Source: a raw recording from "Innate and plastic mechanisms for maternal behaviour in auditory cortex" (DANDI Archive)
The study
The authors imaged calcium in excitatory or inhibitory neurons of the auditory cortex of female mice while playing pure tones, pup distress calls, or calls morphed to be faster or slower. Pup-naive virgins were compared with virgins co-housed with a mother and litter, some with synthetic calls played during co-housing.

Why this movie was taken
It is one of many recordings made before and after pup experience, not chosen for what it shows. Mouse NV63 (C57BL/6 virgin female) was co-housed while slowed calls were played, tested for retrieval every 12 h, and imaged in vivo 24 h after first retrieving pups. Tempo-morphed pup calls (changed interval between syllables) were played during imaging; sound times are not stored. The session name includes 71b, listed as a prototypical call; its other numbers are unexplained. One grey two-photon panel: a calcium indicator (type not recorded) in excitatory neurons, brighter as calcium rises with firing. It is a 59.14 s excerpt (raw frames 1346-1579 of 2020), about 0.26 s per frame, with a 3-frame (0.8 s) running mean, slight smoothing and fixed contrast. Motion and bleaching are not corrected, so brief events are blurred and the picture may shift. Scale not recorded; orientation may be rotated or mirrored.

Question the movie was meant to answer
Do excitatory neurons change their calcium signal while morphed calls are played, and if so which cells, when and for how long?

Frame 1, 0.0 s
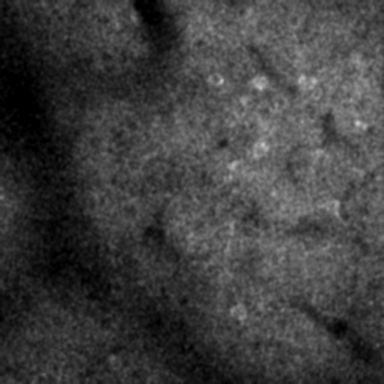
This is a patch of auditory cortex in a living mouse, where excitatory neurons, probably layer 2/3 pyramidal cells, sit in a dense felt of dendrites and axons threaded by blood vessels. When such a neuron spikes, voltage-gated channels let calcium into the soma, the indicator binds it and brightens, and pumps and buffers then clear it over a second or so, so each burst should read as a fast rise and slower fall. Sound reaches these cells through the thalamus, and local inhibition usually keeps their responses sparse. The experiment asks whether pup calls with altered syllable timing drive them in a virgin that has just learned to retrieve pups while hearing slowed calls.

At this moment most of the population appears quiet. Roughly ten somata stand out from the diffuse neuropil glow, several as rings because the indicator fills the cytoplasm and is largely kept out of the nucleus; one isolated ring lies near a small vessel. Their brightness could be resting calcium or heavy expression as easily as firing, which a single frame cannot separate. Unlabelled blood leaves vessels dark, and the broad dark band is probably the shadow of a large surface vessel, hiding any neurons beneath it.

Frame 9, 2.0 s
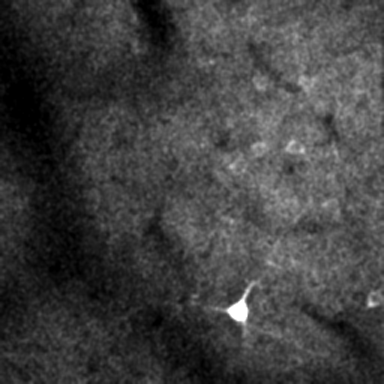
The isolated ring cell beside the small vessel has fired a strong burst. It stayed dim until 1.3 s, was bright by 1.8 s with its nucleus still darker, and by 2.0 s its soma exceeds the display range, so its true peak is hidden. Calcium has also risen in its processes: a thick one, probably a main dendrite, and thinner ones now stand out from the soma. Spikes travelling back into the dendrites and opening calcium channels there would explain this. The angular soma fits a pyramidal neuron.

Two other cells, one at the edge of the field and one in the central group, appear by 1.8 s, much more weakly. Such near-synchrony suggests shared input, perhaps a call, but without sound times spontaneous activity fits equally well. Most neighbours stay quiet, so the response is sparse. A few earlier bright somata have faded, through calcium clearance or a slight focus shift; a focus shift alone is unlikely to explain the large burst.

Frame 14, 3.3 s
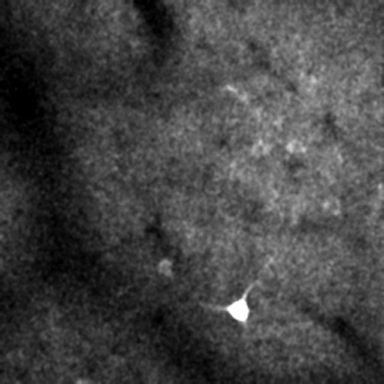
The strongly active neuron still holds high calcium more than a second after its burst, its soma above the display range throughout, so continued firing and slow clearance cannot be told apart. Its thinner processes behave differently: a long, fine branch is clearest at 2.3 s and has faded by 2.8 s, while the thick dendrite stays bright. Thin branches have more membrane per volume, so pumps can clear them faster, though slight focus drift could also hide them. The edge cell fades over the same period, consistent with a briefer, weaker burst.

Activity has meanwhile appeared elsewhere. Short neurite segments near the central group brighten at 2.3–2.8 s, then dim; a longer one emerges at 2.6 s, peaks near 2.8–3.1 s and is fading. They are probably dendrites of neurons outside the imaging plane, carrying back-propagating or local spikes. Another soma beside a small vessel brightens from 3.1 s. These staggered onsets argue against one synchronous volley, but cannot establish call-driven firing.

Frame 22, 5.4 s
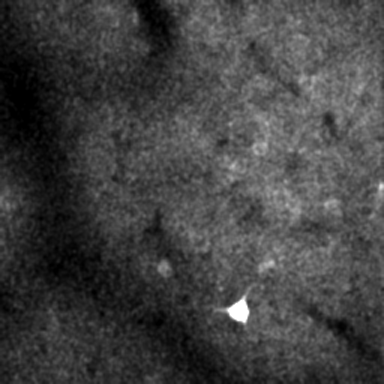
The strongly active neuron is still loaded with calcium more than three seconds after its burst. Its soma never drops below the display limit, while its processes stand out again at 3.6–4.1 s, including a fine one below the soma, and then dim by 5.4 s. Renewed spiking could explain this, but a vessel elsewhere also changes sharpness, so the focal plane may have moved.

A patch near the far end of its main dendrite appears from 3.6 s and persists as the dendrite nearer the soma fades. It may be a neighbouring cell, a local dendritic signal or a segment newly in focus.

Three other cells are active together. The soma beside the small vessel peaks at 3.6–3.8 s and then declines slowly. A central-group cell above a dark vessel profile, which had been partly bright since about 2 s, also peaks at 3.6–3.8 s and is nearly back to background by 5.1 s, so its signal lasted some three seconds, probably from repeated spiking. A different cell at the field edge, well separated from the one that fired near 2 s, rises from 3.1 s and is brightest from 4.9 s. The overlap of these rises would fit shared input. Most of the population stays quiet.

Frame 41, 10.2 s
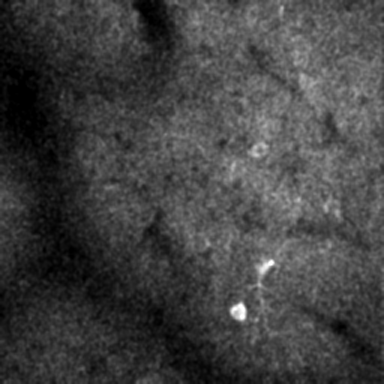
A second neuron has become active beside the strongly active one. Between 9.5 and 10.2 s, calcium signal appears in its thick, elongated part and in fine branches that run past the first soma without visibly joining it. Back-propagating spikes could fill such an arbor this quickly. It includes the patch that faded by 6.9 s, so that patch more likely belonged to this neuron than to the first cell's dendrite, as I had allowed.

The first neuron stays above the display limit through 9.5 s, then falls enough by 10.2 s to show a darker interior, probably its nucleus. This fits calcium finally clearing about eight seconds after onset, though its dendrites also vanish and nearby vessels and somata change shape, so a focal shift contributes. Its processes and the soma by the small vessel had faded by 7.7 s and returned together at 8.7 s, which favours focus over renewed spiking there. The edge cell is gone by 6.9 s. Activity remains confined to a few cells, with no population-wide response.

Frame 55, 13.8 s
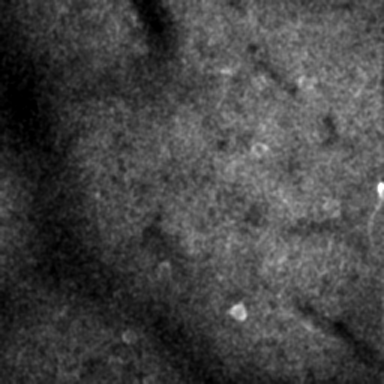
The first neuron's decline is interrupted by what is probably another burst. Its soma dims to 12.3 s, brightens by more than a third to a peak at 13.1 s, when part of it touches the display limit again, and then loses about half of that within a second. Its outline also sharpens to a pointed corner then, so a focal shift may add to the rise, but the central ring cell does not brighten with it. Part of the long signal is therefore repeated firing.

The second neuron clears its calcium. It peaks at about 10.8 s, by when its fine branches have largely gone; the thick part is down sharply by 11.5 s and has almost vanished by 13.3 s. This fits a short burst followed by extrusion, fastest in thin branches. Several fine neurites in the central group brighten at 11.3–12.3 s, probably dendrites of cells outside the plane.

The edge cell that was active near 5 s, the third cell, fires much more strongly. It rises from 13.3 s and is intense by 13.8 s, with signal along a thin process, probably a dendrite invaded by spikes. The soma by the small vessel and a small ring beyond the large vessel shadow begin to brighten with it, as if sharing an input, though a focal shift could also reveal such faint cells.

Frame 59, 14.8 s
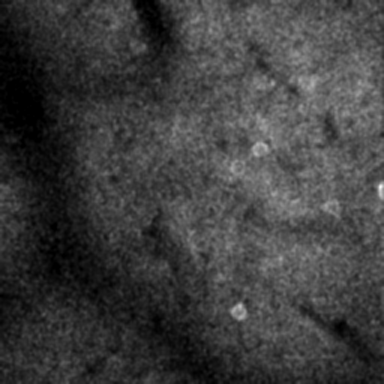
A brief joint activation is dying away. The third cell, at the field edge, holds its peak to about 14.1 s and has lost roughly a third of it by 14.8 s, its thin process going first at 14.3 s. Faster clearance in the dendrite could explain that order. The two dim cells beside the large vessel shadow peak at 14.1–14.3 s and fade by 14.8 s. They rose and fell in half a second or so either side of the third cell's peak, as small bursts would, so shared input is plausible. The tissue barely moved sideways, but movement in depth cannot be excluded, because the central ring cell fills out to a complete ring and a neighbouring ring begins to emerge by 14.8 s.

The first neuron keeps dimming, and its interior is now darker than its rim. This weakens my earlier suggestion of a nucleus filled with indicator: the earlier section may have included more cytoplasm above or below it. After its rise at 13.1 s its signal halved in under a second, so the cell can clear calcium quickly, and its long opening signal probably reflects continued firing more than a slow indicator.

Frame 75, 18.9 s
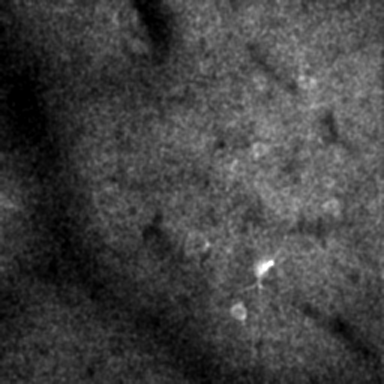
The second neuron has fired again, about seven seconds after its earlier burst, so its near-disappearance by 13.3 s reflected calcium clearance more than loss from the plane. It is not visible at 16.1 s, its thick part and a thin lower process show calcium by 16.9 s, and at 17.4–17.7 s the thick part is above the display range with the lower process visibly forked. The signal dips to 18.4 s and climbs again by 18.9 s, with a broader glow around the thick part, which fits a soma just off the focal plane. A short neurite some way from the cell and a patch beyond the large vessel shadow follow the same two steps, so the dip more likely separates two bursts than marks a focal shift. The neurite may belong to the same cell; the distant patch more likely shares its input.

The first neuron dims until 16.1 s, then peaks at 17.9 s and falls again by 18.9 s, probably a weaker burst. Overlap with its neighbour allows shared input, such as a call, but their earlier bursts were staggered. The third cell fades to nothing by about 17 s without any sideways movement of the field, consistent with clearance.

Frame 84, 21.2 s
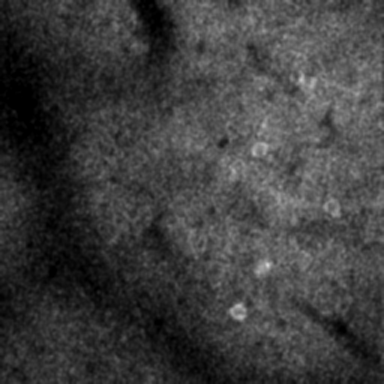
The second neuron's renewed burst peaks at about 19.5 s, stronger than the first step near 17.7 s, and only then does it clear its calcium. The soma and thick part are above the display limit through 19.7 s and then drop, leaving a dim remnant by 21.2 s. The forked lower process is clear at 19.2–19.5 s but mostly lost by 20.0 s, again consistent with faster clearance in thin dendrites. The short distant neurite and the patch beyond the large vessel shadow flash with it near 19.2 s, as they did in the previous step, which makes chance less likely.

The first neuron dims to 19.7 s, brightens to a peak at 20.5 s and has lost about half of that rise by 21.2 s. At 20.0 s a fine process runs between its soma and the second cell. It may be the first neuron's own dendrite, or one limb of the second neuron's fork, which points the same way, and it is not evidence of a connection. The opposite changes could partly reflect a focal shift. If this is firing, its quick decay suggests the earlier eight-second signal came from sustained firing or a larger calcium load more than from a permanently slow indicator.

A short neurite beside a vessel also brightens and fades, peaking at 19.5 s.

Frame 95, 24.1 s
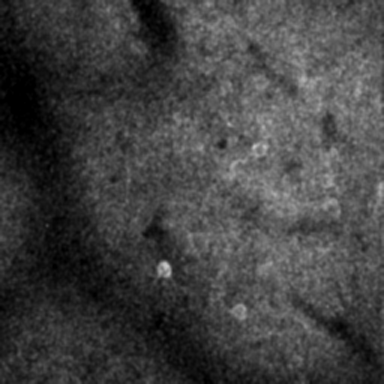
The soma by the small vessel, beside the large vessel shadow, has just fired a strong burst; this fourth neuron is the same cell that was bright from 3.1 to about 6 s. It is indistinguishable from background at 23.6 s, clear by 23.8 s and among the brightest somata by 24.1 s, with a mottled interior and short processes at its base, probably proximal dendrites. So fast a rise in a single cell, while the first neuron and central ring cell stay in view, fits spike-driven calcium entry better than a focal shift.

The third cell, at the opposite field edge, brightens more weakly at the same moment, and a fine neurite near the first neuron shows too. The third and fourth cells also rose together near 3.5 s and, with the fourth much weaker, near 14 s. Three joint rises about ten seconds apart make shared input, possibly a call, more likely than coincidence, but no sound times are available to test it.

The first two neurons continue to clear calcium: the second is nearly lost by 22.3 s, while the first dims gradually but keeps its outline. The central ring cell's neighbour changes from a ring to a thin curved strand by 23.6 s, more likely a new optical section than firing.

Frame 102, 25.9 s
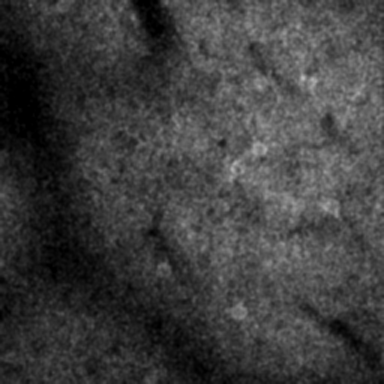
The fourth neuron's burst was brief: its soma peaks at about 24.3 s, is still bright at 24.6 s, and has lost more than half of its signal by 25.1 s. Calcium entry probably stopped, and pumps and buffers then lowered free calcium within about a second. Near 3.6 s the same cell took over two seconds to fall as far, so that earlier activity was probably a longer train. A faint ring stays at the same place to 25.9 s, so the cell has not simply left the plane.

The focal plane may also have moved a little around 25.1 s, because the central ring cell's neighbour changes from a curved strand back to a ring, supporting the earlier view that the strand was another section through it. The first neuron's interior fills in with little change in overall brightness, more likely a section through different cytoplasm than renewed firing.

Small somata near a thin vessel become clearer from 25.3 s, probably for the same reason. The fine neurite and the third cell at the field edge have faded, the latter in step with the fourth neuron, and no other strong burst appears.

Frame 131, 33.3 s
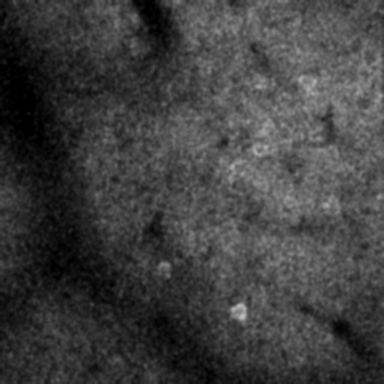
The first neuron has fired again after its longest quiet spell so far. Its soma fades to a faint disc by about 29.7 s and stays dim at 30.7 s, so calcium had returned close to rest. It then rises from 32.0 s to a small peak at 32.5 s, with a fine process lit, and has already dimmed a little by 33.3 s, while the central ring cell barely changes. A weak burst fits this better than focus drift. The angular soma again has a rim brighter than its interior, as expected if most indicator stays outside the nucleus. The signal stays below the display limit, so this burst is probably weaker than the first.

The fourth neuron, lost from 27.1 s, reappears from 32.8 s, close behind the first neuron's peak. The vessel beside it was similarly short at 30.7 s, when the cell was invisible, so a small burst is plausible, though focus may contribute. A soma beside a thin vessel strengthens a little near 28–30 s and fades afterwards, perhaps a modest transient. Reactivation of the same few cells suggests recurring drive, but cannot be tied to calls.

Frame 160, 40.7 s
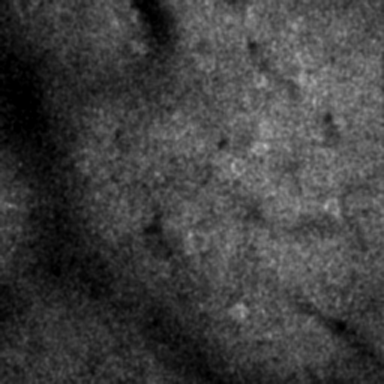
Three cells now fire together. The first neuron, whose small burst had been fading at 33.3 s, fires a new, strong one from 33.5 s: its soma exceeds the display limit at 34.1–34.8 s and thin processes carry signal at 33.8–34.6 s, probably dendrites invaded by spikes. The third cell at the opposite field edge rises from 33.8 s and the fourth neuron from 34.1 s, and both peak at 34.6–34.8 s and are nearly gone by 35.8 s. This joint rise again comes about ten seconds after the previous one near 24 s. Shared input, possibly a call, is the simplest reading, and sideways movement of the field is far too small to create it.

The first neuron falls well below the limit by 36.1 s and loses its processes. It then brightens alone to a second peak at 36.9 s, probably another burst, halves in under a second and declines to a faint disc by 40.7 s. This faster clearance supports sustained firing or a larger calcium load behind the earlier eight-second signal.

The fourth neuron fires once more without the other two, peaking at 39.7 s and fading by 40.7 s. The vessel beside it was similarly short at 38.1 s without the cell visible, so a separate burst is plausible. Most of the population stays quiet.

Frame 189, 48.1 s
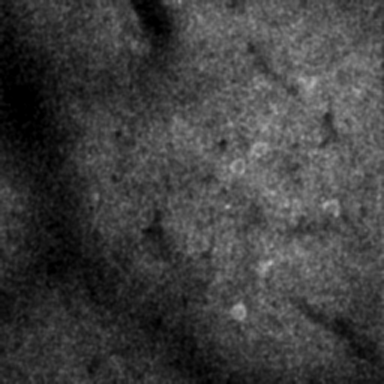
The first neuron has fired another strong burst after drifting back toward rest. Its soma fades to a faint disc by 43.3–44.5 s, rises steeply from 45.3 s and peaks at 45.8 s, with signal in a process that points toward the second neuron, probably a dendrite invaded by spikes. The process is lost by 46.9 s, while the soma is still bright and falls to a modest ring by 48.1 s. Losing half of the signal in about a second again argues that the opening eight-second signal was not simply slow indicator. A darker centre throughout fits indicator mostly outside the nucleus.

The third cell, at the field edge opposite the large vessel shadow, brightens briefly at 45.3–45.8 s, and the fourth neuron shows only a faint rise near 46 s. This repeats their joint activity near 34.6 s, again after about ten to eleven seconds, and strengthens the case for shared input.

The second neuron then fires a moderate burst after the first. A thin, beaded process lights at 47.1 s, its thick part peaks at 47.6 s and an elongated remnant is fading at 48.1 s. A short neurite segment well away from both cells flashes at 46.9–47.9 s, probably a dendrite of a neuron outside the plane. The sharper central rings and somata by the thin vessel more likely reflect focus.

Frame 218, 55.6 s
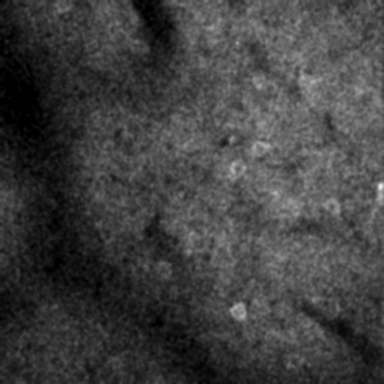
The first neuron has fired yet another strong burst, about five seconds after its last. Its soma is modest at 49.4 s, exceeds the display limit by 50.7 s with fine processes lit, including one toward the second neuron, and is back to a modest ring by 53.0 s. The processes dim first again, consistent with spikes invading thin dendrites that clear calcium quickly. The fourth neuron brightens faintly at 50.4–50.9 s. The second neuron's thick part fades through 49.4 s and is absent at 50.7 s, so those two neighbours did not fire together, and the third cell does not join this burst either.

The third cell rises instead from 54.0 s to a peak at 55.3 s, with signal along a thin process. The fourth neuron rises weakly with it, peaking at about 55.0 s, and the first neuron shows a slight bump at 55.3 s. This is the sixth joint rise of the third and fourth cells, once more about ten seconds after the last. The first neuron joins some of these rises but also fires alone, so any common drive explains only part of its activity.

Short neurites near the central group light up around 49.4 s, probably dendrites of neurons outside the plane. A ring-shaped soma near another field edge is visible only at 53.8–54.5 s, suggesting a brief burst. Activity remains sparse.

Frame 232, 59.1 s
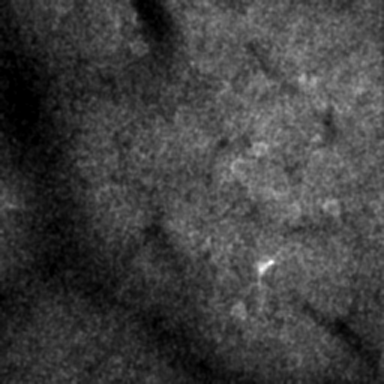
The second neuron has fired its first strong burst in about 40 seconds, after a moderate one near 47.6 s. It is essentially invisible through 57.3 s, and faint traces of its thin processes appear at 57.9 s. By 58.6 s its thick part is near the top of the display range and the forked lower process is lit, along with a fine branch on the opposite side. The same fork showed in the bursts at 17.4 and 19.5 s, so this is the same arbor, probably invaded by back-propagating spikes. By 59.1 s the branches are dimming while the thick part stays bright, again consistent with faster clearance in thin dendrites. The short distant neurite and the patch beyond the large vessel shadow flash with it at 58.4–58.9 s, as they did in both earlier strong bursts, so a shared input, or for the nearer neurite the same cell, is more likely than coincidence.

The first neuron meanwhile clears to a dim disc and does not join in, so these two neighbours' bursts remain largely independent. The third cell weakens at 56.1 s, recovers briefly at 56.3–56.9 s and fades after that.

Across the minute a few neurons fire repeatedly while most stay quiet. The third and fourth cells kept in step with each other at intervals of roughly nine to eleven seconds, the first joined some of those rises, and the second followed its own course. A recurring input such as a call would fit, but without sound times none of this can be assigned to calls.

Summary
Excitatory neurons in auditory cortex admit calcium when they spike, then pump and buffer it away, so the indicator reports bursts as a fast rise and slower fall. Here a few cells fired repeatedly while most of the population stayed quiet, as in awake rat auditory cortex, where sounds strongly drive fewer than 5% of neurons at any instant (PMC2214813). The first neuron burst at about 1.8 s, kept a high calcium signal for roughly eight seconds and probably fired again at 13.1 s. Weak bursts followed near 17.9, 20.5 and 32.5 s, and strong ones near 34.6, 36.9, 45.8 and 50.9 s, most falling by half in about a second. Its neighbour, the second neuron, was weakly active at 3.6–5.6 s and burst at about 10.8, 17.7, 19.5, 47.6 and 58.9 s, lighting up the same dendrites. The third cell, at the field edge, peaked near 5, 13.8, 24.1, 34.8, 45.6 and 55.3 s, and the fourth, beside the large vessel shadow, rose with it each time, strongly near 3.6, 24.3 and 34.6 s and weakly otherwise, with a separate burst at 39.7 s. Sideways movement was small, but depth was not measured, so faint changes remain uncertain.

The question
The movie answers this partly. Some excitatory neurons clearly change their calcium signal during the session: the first is bright at 10.2 s, a ring at 21.2 s, active again at 33.3 s and dim at 59.1 s. The second is intense at 10.2 and 59.1 s and absent at 33.3 s, and the fourth is visible at 33.3 s, faint at 5.4 s compared with its peak, and absent at 21.2 s. Most signals last one to four seconds, apart from the first neuron's opening eight. The third and fourth cells recur together every nine to eleven seconds, which is what a regularly repeated stimulus could produce, but a slow internal rhythm could too. Whether calls caused any of this is not answered, because sound times are missing. One excerpt from one animal also cannot show an effect of call tempo or pup experience.

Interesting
1. The first neuron's opening signal far outlasted its later ones. It probably fired for longer, because later bursts halved in about a second, and in another recording of the same field it again stayed near the display limit for about seven seconds. I am moderately confident, but saturation hides the peak. Simultaneous cell-attached recording would count the spikes.

2. The second neuron's thin branches lit up with its thick part and usually dimmed first (10.2 and 59.1 s). Back-propagating spikes followed by faster clearance in thin dendrites would explain this. I am confident of the pattern, less of the mechanism. A short distant neurite flashed with it here and in the other recording, so it may be the same cell's; a patch beyond the large vessel shadow did so only here. Faster imaging across several planes, with spikes evoked by current injection, would test this.

3. The third and fourth cells, on opposite sides of the field, rose together six times, while the first and second, side by side, mostly did not. Common input, perhaps calls, may reach the first pair. I am fairly confident of the joint timing in this excerpt and unsure of its cause: in the other recording the pair was only weakly coupled and showed no such interval, and movement in depth could contribute. Aligning traces corrected in three dimensions to repeated calls and silent trials, then measuring correlations, would separate these.

